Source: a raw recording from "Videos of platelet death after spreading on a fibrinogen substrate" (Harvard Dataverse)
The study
Blood platelets are placed on a 100 µg/ml fibrinogen substrate and filmed by epifluorescence after spreading. The deposit holds three distinct videos, collected around the topic of platelet death after spreading; not every platelet shown necessarily dies. Species, agonist and fluorescent label are not recorded, and there is no designated control.

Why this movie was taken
It is the first and longest field of one video, source frames 1-152 of 238; the source later moves to other fields, which are separate files and not independent experiments. Flow is inferred only from the file name; its rate, direction and timing are unknown. Single panel, one grey channel; bright outlines suggest a membrane or surface label (inferred), and brightness is not a known readout of calcium or viability. About 0.096 µm per pixel, field 46 x 34 µm. Frame interval, real times and time since adhesion are unknown. Processing: green component of a lossy pseudocoloured AVI, scale-bar strip cropped, 4x4 pixel averaging, fixed contrast, no registration or bleach correction. Focus and stage position vary, so whole-field blur, shifts or brightness changes are likely instrumental; the brightest areas may be saturated.

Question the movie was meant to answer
What, if anything, changes in the shape, outline, surface and fluorescence of individual platelets on fibrinogen during the recording, and do different platelets in the field behave alike?

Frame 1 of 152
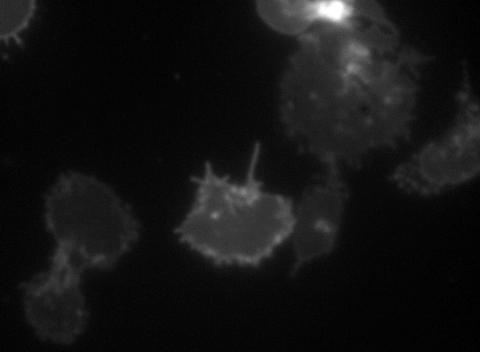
These are blood platelets that have already attached to fibrinogen and flattened. In other work, integrin αIIbβ3 binds the fibrinogen and signals to the actin cytoskeleton, so that a small disc sends out filopodia, fills the gaps with lamellipodia and becomes a thin sheet that actomyosin keeps under tension. Holding that shape takes ATP, controlled calcium and an intact membrane; platelets that die after spreading can lose the sheet, bleb or balloon, and expose phosphatidylserine. The recording asks whether any of these platelets change shape, outline or surface, and whether neighbours do so together.

They already differ at the start. The central platelet is about 11 µm across, with a finely spiked, label-rich margin on its broad side; its opposite side is concave and carries a straight filopodium 4-5 µm long, probably actin-filled. The large, dim, scalloped body beyond it may be one very spread platelet or several overlapping ones. The intense spot at its far edge, beside a smooth, rounded profile, could be piled or folded membrane, or a thicker platelet or aggregate. Two other platelets are joined by a strand-like bridge, either adhesion between them or stretched membrane. One frame cannot show which platelets are still spreading, stable, retracting or dying, and brightness does not report viability.

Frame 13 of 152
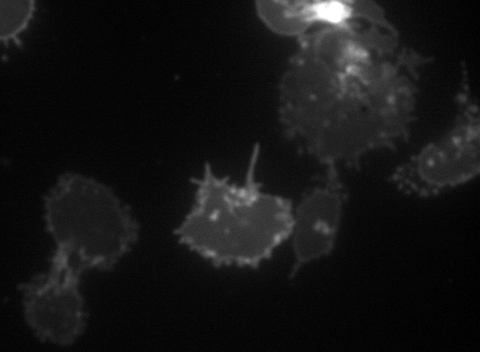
The platelets hold their spread shapes over this interval, with no retraction, ballooning or detachment. The central platelet keeps its footprint, spiked margin and long filopodium, and the strand-like bridge between the paired platelets persists. Integrin anchorage and the cortical cytoskeleton are therefore probably still balancing membrane tension, although an unchanged outline does not prove a platelet is alive.

Most of the added detail comes with sharper focus across the field, so brighter spots and crisper rims need not be new membrane structures. The platelet nearest the large scalloped body's outer side is the one to watch: its fringe and thin tail now resolve into separate beads, and discrete spots stand out on its body. Beading could mean that membrane left on the fibrinogen is breaking into vesicles or retraction remnants, but it was already granular at the start, so this may only be better resolved. Curved outlines now visible inside the large body's upper part favour overlapping platelets or folded membrane there over a single flat sheet.

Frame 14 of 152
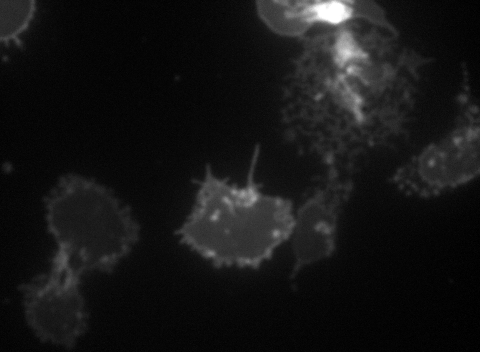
The large spread platelet body loses its continuous sheet between these two frames. Its even, spike-edged lamella becomes a dim mesh of strands and beads over nearly the same footprint, while label gathers into a thick, irregular ridge running from the intense spot into the former sheet. Focus cannot explain this, because the central and paired platelets stay sharp and intact.

The membrane has probably torn or pulled back inward, leaving pieces still anchored to fibrinogen. Calcium overload with calpain cutting the cytoskeleton's links to integrin, or actomyosin contraction against fixed adhesions, could do this; flow could also help peel the sheet. None of these is measured here.

The small platelet linked to it also changes: its near margin becomes granular and less continuous, though its body persists. Collapse may have spread through their contact, or both may have failed independently. The resemblance to the beaded fringe of the outer platelet strengthens the idea that those beads are retraction remnants.

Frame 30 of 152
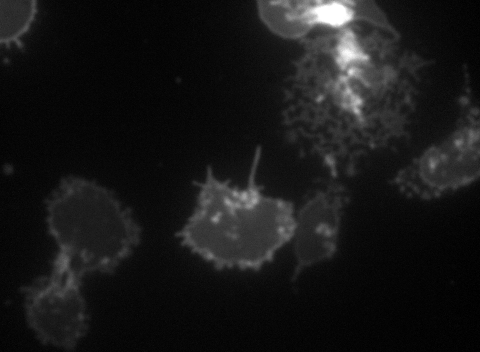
The collapsed body has gone from a fast failure into near-stillness. Its mesh of strands and dark gaps keeps the arrangement it took when the sheet failed, on almost the same footprint, and only becomes slightly more distinct. This fits membrane that broke up at once and is still pinned to fibrinogen at many points, with at most slight drawing of the stretches between pins into cords. The thick ridge loses its pointed tip early and becomes stubbier, probably from residual contraction or relaxation of folded membrane, then barely moves. No lamella regrows.

The link to the small platelet parts early in the interval, leaving a short stub on the mesh side and a clear gap. The small platelet keeps its body and tail despite its frayed near margin, which weakens the idea that collapse was spreading through their contact.

The central platelet keeps its outline and filopodium while the bright spots along its concave margin and inside it rearrange, as do those in the outer platelet. These may be membrane folds or vesicles, and they show no sign of imminent collapse. The paired platelets are unchanged.

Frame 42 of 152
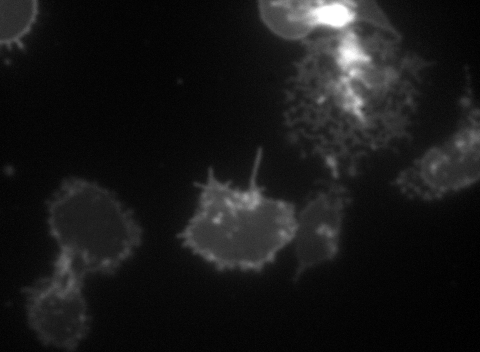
The collapsed platelet has reached a near-standstill: its mesh keeps the same footprint, and the ridge and the stub left by the broken link stay in place. At most, some strands toward the mesh's outer edge become slightly more cord-like. Membrane tension has probably been largely spent, leaving remnants pinned to fibrinogen with little force to pull them further in. The absence of any new lamella fits lost actin-driven spreading, though it does not prove death.

The neighbours show no sign of following. The central platelet keeps its spikes and filopodium, with only small shifts among its inner spots, which are probably membrane folds or vesicles. The small platelet retains its body and tail beside the frayed margin, further weakening the idea of collapse spreading by contact. The outer platelet's beaded fringe also persists without advancing into its body, so the beads look like stable remnants rather than an ongoing breakdown. Slight late softening across the field is focus, not membrane loss.

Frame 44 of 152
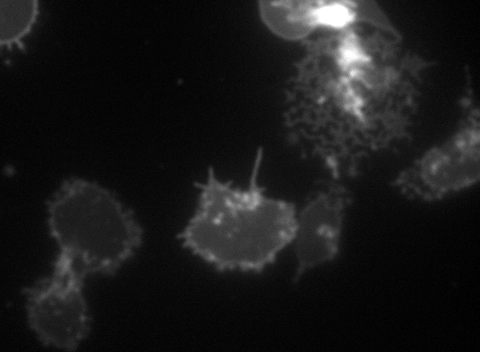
The platelets did not visibly change over this interval. A brief loss of focus blurs every cell at once and then clears, and the same structures return in place: the central platelet's spikes, long filopodium and inner spots, the bridge between the paired platelets, and the small platelet's frayed margin and tail. This reversible, field-wide blur is unlike the earlier collapse, which struck one body and did not recover.

The collapsed platelet's mesh also comes back with essentially the same strands, gaps, ridge and broken stub. Its remnants are therefore probably fixed to fibrinogen at many points rather than drifting loosely, which supports the view that most of the pulling has ended. With only two frame steps, slower thinning or rearrangement would be missed, and the stability of the neighbours still does not show that they are alive.

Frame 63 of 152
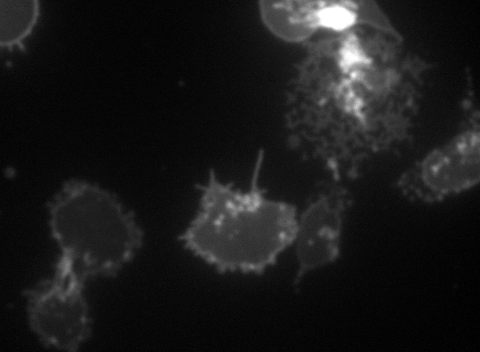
The small platelet gains a discrete, label-rich spot, about half a micrometre wide, while the rest of the field stays nearly still. The spot is absent at frame 59, present at frame 60, and moves a little under a micrometre away from the tail by frame 63. It could be a vesicle carried inside the platelet, or a microparticle that settled from the medium and slid over the upper membrane; the label cannot tell these apart. Some of the label already gathered at this platelet's outer edge also shifts, but its outline, frayed margin and tail persist.

The outer platelet's fringe keeps the same separate beads in the same places. They look like stable retraction remnants pinned to fibrinogen, and not like tethers still pinching into vesicles; the crisper look at some moments follows focus.

The collapsed platelet's mesh, ridge and stub also stay pinned. A rounded patch about one micrometre across at the mesh edge becomes clearer, perhaps a vesicle. The slit in the paired platelets' bridge and the central platelet's spikes and filopodium are unchanged, so no second collapse is under way.

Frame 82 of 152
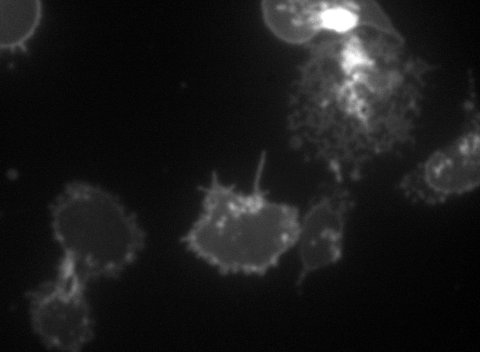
The platelets did not visibly change over this interval. The new spot in the small platelet has stopped moving and now sits in one place on or inside its body, as expected if a vesicle or settled microparticle has been captured by the membrane or cortex.

The collapsed platelet's ridge, mesh and broken stub hold their places. The rounded patch at the mesh edge stays about one micrometre across, which gives no support to active swelling. A dark notch at the lower end of the ridge lies where an unlabelled dark speck was already present before the collapse, at the same place in the image while the cells drift past it, so it is not an opening in the membrane.

The outer platelet keeps an intact body rim and the same fringe beads. The slit in the paired platelets' bridge has not widened. The central platelet keeps its spikes and filopodium, and the small platelet its body and tail, so no second collapse has begun.

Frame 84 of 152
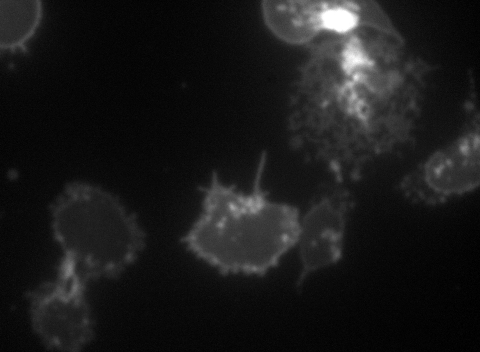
The platelets did not visibly change over these two frame steps. The collapsed platelet's mesh, ridge and broken stub stay in place, as expected if the remnants are pinned to fibrinogen with little tension left to move them; the slight softening of their strands is within what a small focus shift would produce.

The outer platelet's intact rim and separate beads, the central platelet's filopodium, the spot parked in the small platelet and the slit in the paired platelets' bridge all persist. No second collapse starts here, but so short an interval says little about slow change or about whether these platelets are alive.

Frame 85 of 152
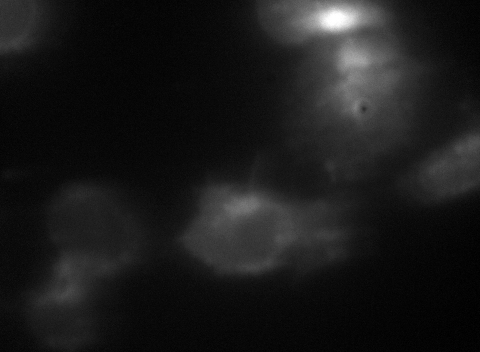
No platelet can be shown to have changed over this single frame step. Every cell loses its fine detail together, including the central platelet's spikes, the outer platelet's beads and the collapsed platelet's mesh. That is defocus, not simultaneous membrane failure. The main bodies, the paired platelets' connection and a faint trace of the long filopodium remain, and the total label in the field is about what it was, so nothing suggests a second collapse or detachment. Membrane loss would have removed label from particular cells; here the light is only spread out.

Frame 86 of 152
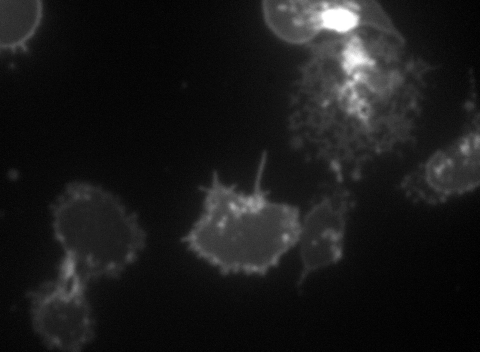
The platelets come through the defocus with no visible change. The central platelet's spikes and long filopodium, the slit bridge between the paired platelets, the small platelet's frayed margin and the outer platelet's separate beads all return. One out-of-focus frame therefore hid no second collapse or detachment, though a single step cannot reveal slow change.

The collapsed platelet's mesh, ridge and broken stub also return in their earlier arrangement, as expected if the remnants remain pinned to fibrinogen. Beside them, the body holding the intense spot keeps a smooth, continuous rim where it meets the mesh. This favours a separate, overlapping platelet whose membrane outlasted its neighbour's failure, although a surviving part of the same platelet is still possible.

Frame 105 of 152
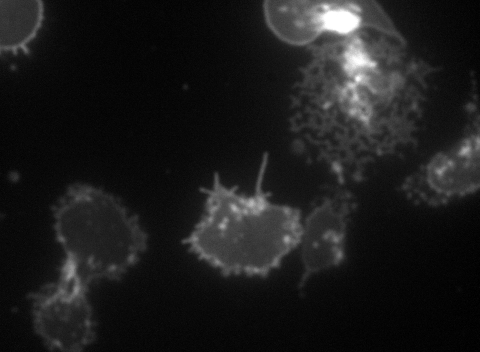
The collapsed platelet's remnants hold the same labyrinth of short, winding cords and dark gaps on the same footprint, without regrowth. The cords look sharper here, but the central platelet's spikes sharpen with them and the mesh pattern itself does not change, so this is better focus and not new breakage. Membrane pinned to fibrinogen at many points can keep such a pattern passively, without a living cytoskeleton. The rounded patch at the mesh edge resolves as a discrete disc a little over one micrometre across, consistent with a stable vesicle or membrane fragment.

The small platelet keeps its frayed margin, tail and captured spot, and label stays concentrated along its outer edge. The outer platelet's rim and fringe beads, the central platelet's filopodium and the paired platelets' bridge also hold, so collapse remains confined to one platelet.

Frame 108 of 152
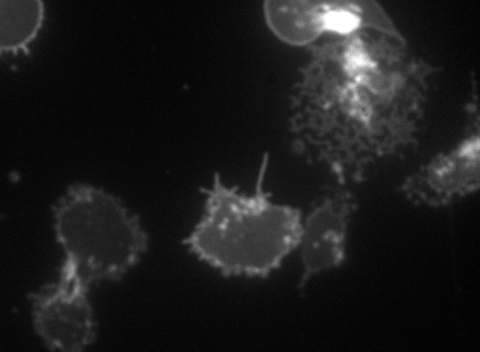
The outer platelet now fails abruptly, the second collapse in this field. Its body keeps a smooth, continuous rim through frame 107, then within one frame step the rim breaks into granules, the even body sheet turns mottled, and label brightens into a mass on the side away from the beaded fringe. Neighbours stay sharp, so this is not defocus.

The speed and the sheet-to-granules pattern resemble the first collapse. The sheet has probably ruptured or recoiled from its adhesions, leaving anchored fragments while membrane piles up; calcium-driven cytoskeletal cleavage or contraction could cause this, but neither is measured. The fringe beads stay put, supporting their being older remnants. A faint thread also appears from the platelet's lower margin, perhaps a membrane tether drawn out by recoil or flow.

Collapse is therefore no longer confined to one platelet. The long delay and the gap between the two bodies suggest separate timing over direct spread. The central, small and paired platelets and the first mesh do not visibly change.

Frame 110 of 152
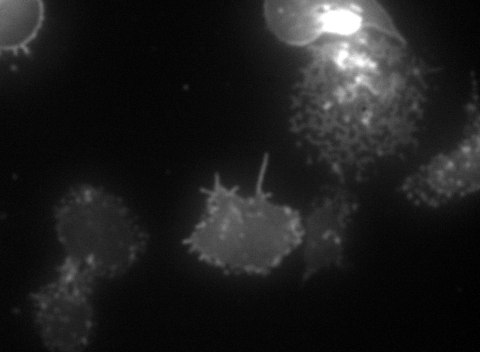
Raised membrane in nearly every platelet begins to change at once, while membrane lying on the fibrinogen stays as it was. At frame 109 a haze grows around the thicker bodies, and at frame 110 the central platelet's inner spots and concave margin lose label, and the small and paired platelets lose their clear rims. The central platelet's filopodium and the outer platelet's fringe beads keep their sharpness, and the filopodium keeps its brightness, so focus or illumination alone does not explain this. Upper folds have probably lifted, torn or let go of their label. The smooth disc at the mesh edge shrinks from over one micrometre to a half-micrometre dot, and a similar disc beside the paired platelets loses most of its label: vesicles may have burst or been pulled off, leaving their footprints.

The outer platelet's piled-up membrane disperses into separate spots, and its thread shortens and then vanishes, as a broken or retracting tether would. The first mesh keeps its footprint, but part of its ridge breaks away.

Such near-simultaneous change suggests a shared trigger. The onset of flow or a change in the bath could do this, but neither was recorded. The intact body at the field's corner also brightens and blurs inside its sharp spikes, so whether all the change will last cannot be judged yet.

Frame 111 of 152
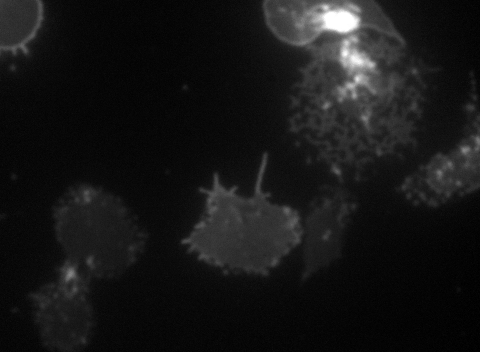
The platelets have lost much of their raised membrane label, leaving mainly what lies on the fibrinogen. The haze clears, the central platelet's concave margin is now less than half as bright as before the disturbance, and an almost even sheet remains with its spikes and filopodium. The small platelet loses its rim, the captured spot and the label at its outer edge, keeping a flat, angular footprint and a tapered tail. The paired platelets also lose most of their rims, although their connection persists.

The filopodium keeps nearly all its brightness and sharpness, and the corner body and the body beside the first mesh return to about their earlier brightness with unbroken rims. Dimmer illumination or refocusing would have altered these too. Upper folds and rims were therefore probably torn away, or collapsed and released label; membrane pinned through adhesions would resist this. Flow is a plausible cause but was not measured, and loss of the upper membrane is inferred from the label alone.

This differs from the two earlier collapses, because the central, small and paired platelets keep a continuous sheet. The outer platelet stays granular. The first mesh keeps its labyrinth, now visible where part of the ridge has gone, so that part had lain above the pinned membrane.

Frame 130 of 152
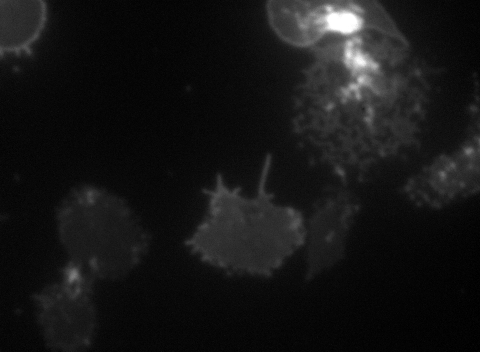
The field stays quiet, and the lost label does not return. The central platelet remains an almost even sheet with its spikes and filopodium, and the small platelet remains a flat, angular footprint without its former rim or captured spot. The paired platelets keep their connection but not their full rims. Persistence through changing focus supports real loss of raised membrane or its label over a passing optical effect. No platelet rebuilds folds or extends a new lamella, so no recovery is visible, though that does not prove death.

The outer platelet's granules and brighter spots keep their arrangement, with no further recoil, so its fragments are probably pinned to fibrinogen with little tension left to move them. The first mesh, its remaining ridge pieces and the broken stub also hold their places. Late softening of strands and granules accompanies blunter detail in the other platelets and fits a small focus drift, so I would not read it as membrane fusing or dissolving.

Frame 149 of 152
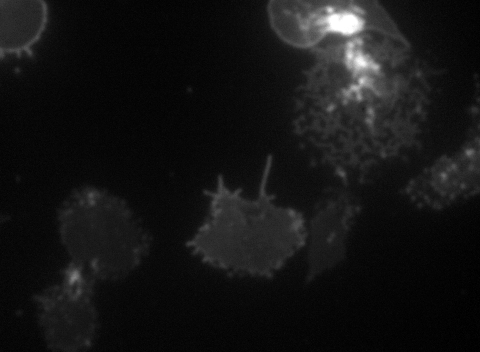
The platelets did not visibly change over this interval, so both collapsed bodies remain in their quiet phase. The first mesh regains the winding cords and gaps that had softened by frame 130, most of it within the first few frames, while the spikes of the central platelet sharpen too. This supports focus drift as the cause of that softening, and shows that the cords had not fused or dissolved. The ridge pieces, the broken stub and the outer platelet's granules keep their arrangement, as expected of membrane probably pinned to fibrinogen with little tension left and no actin-driven respreading.

The central platelet keeps its filopodium and an even sheet, the small platelet its flat footprint and tail, and the paired platelets their connection, so no third loss of a continuous sheet has begun. Even with the spikes sharp again, the central platelet's inner spots and the small platelet's rim do not come back, which supports lasting loss of raised membrane or its label. The slow dimming is shared by the intact corner body and the filopodium, so it is more likely bleaching or label leaving than further shedding.

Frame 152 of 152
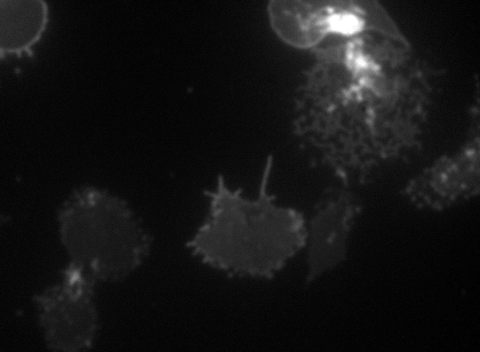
The platelets did not visibly change over these last three frame steps. Both collapsed bodies stay quiet: the first mesh keeps the same winding cords, ridge pieces and broken stub, and the outer platelet keeps its granules. This fits membrane fragments that are probably still pinned to fibrinogen, with little tension left and no actin-driven respreading.

The central platelet ends as an even sheet with its spikes and long filopodium, the small platelet as a flat footprint with its tail, and the paired platelets with their connection but without their full rims. The field therefore closes with two abrupt losses of a continuous sheet, and with neighbours that kept their sheets but lost much of their raised label. The first collapse came while its neighbours stayed largely intact. The second came just before the near-simultaneous loss around it, so a shared trigger acting on platelets of different fragility is plausible for that one. Whether any of these changes were deaths, and whether the platelets with sheets are alive, cannot be told from outline and brightness; a calcium or phosphatidylserine marker would be needed.

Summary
Platelets on fibrinogen hold themselves flat through integrin adhesions, known from other work, that resist tension from membrane and actomyosin. In this field that balance fails abruptly in some cells, and raised membrane is later lost from most others. Real times are unknown.

The large scalloped body loses its continuous sheet between frames 13 and 14, becoming a mesh on nearly the same footprint, with membrane piled into a ridge. Its link to the small platelet soon parts, and the mesh pattern then hardly changes. The outer platelet's fringe is already beaded by frame 13 and stays so; its body turns granular between frames 107 and 108. Neither body respreads by frame 152.

Over frames 109–111 the central, small and paired platelets lose much of the label in their folds, inner spots and rims, and part of the first ridge disappears. Their sheets on the fibrinogen remain, with the central platelet's spikes and filopodium. Two other bodies recover their earlier brightness and keep their rims. The lost label never returns. The defocus at frame 85 reverses and is not a cell response.

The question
The movie answers this partly. Spread platelets can change shape and surface suddenly. Frames 13–14 and 107–108 show two losses of a continuous sheet while adjacent cells stay sharp, so neighbours do not behave alike. Frames 109–111 show a near-simultaneous loss of raised label in most, but not all, bodies. Focus and illumination do not explain it, because the filopodium and the recovering bodies keep their brightness and sharp edges. The second collapse comes one frame step earlier, so it may belong to the same event; the first does not. Flow is a plausible trigger: a thread about 12 µm long streams from the outer platelet at frame 108, and in the next field of this recording a spread sheet gives way within one frame to out-of-focus haze and remnants on the substrate. Flow, cause and death remain unproven without flow records, a control, or calcium or phosphatidylserine markers.

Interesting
1. Collapse keeps the footprint. The first mesh barely contracts from frame 14 to 152, suggesting that adhesions outlast the sheet. The persistence is clear; pinning is probable. Imaging integrin, talin and actin with the membrane, with and without calpain inhibition, would test it.

2. Raised and adherent membrane part company at frames 109–111. The central platelet's concave margin loses over half its label while its filopodium loses about 6%, and two micrometre-wide discs become small dots. Tearing, flattening with release of label, and vesicle rupture all fit. Z-stacks during a timed flow step, with a cytosolic dye to report leakage, would separate them.

3. The beaded fringe is present some 95 frames before the outer platelet collapses and does not advance. It may mark earlier retraction, but it gives no warning of timing, and the small platelet frays at frame 14 without losing its sheet. Scoring margins in many platelets before failure, alongside calcium imaging, would show whether fringes predict collapse.

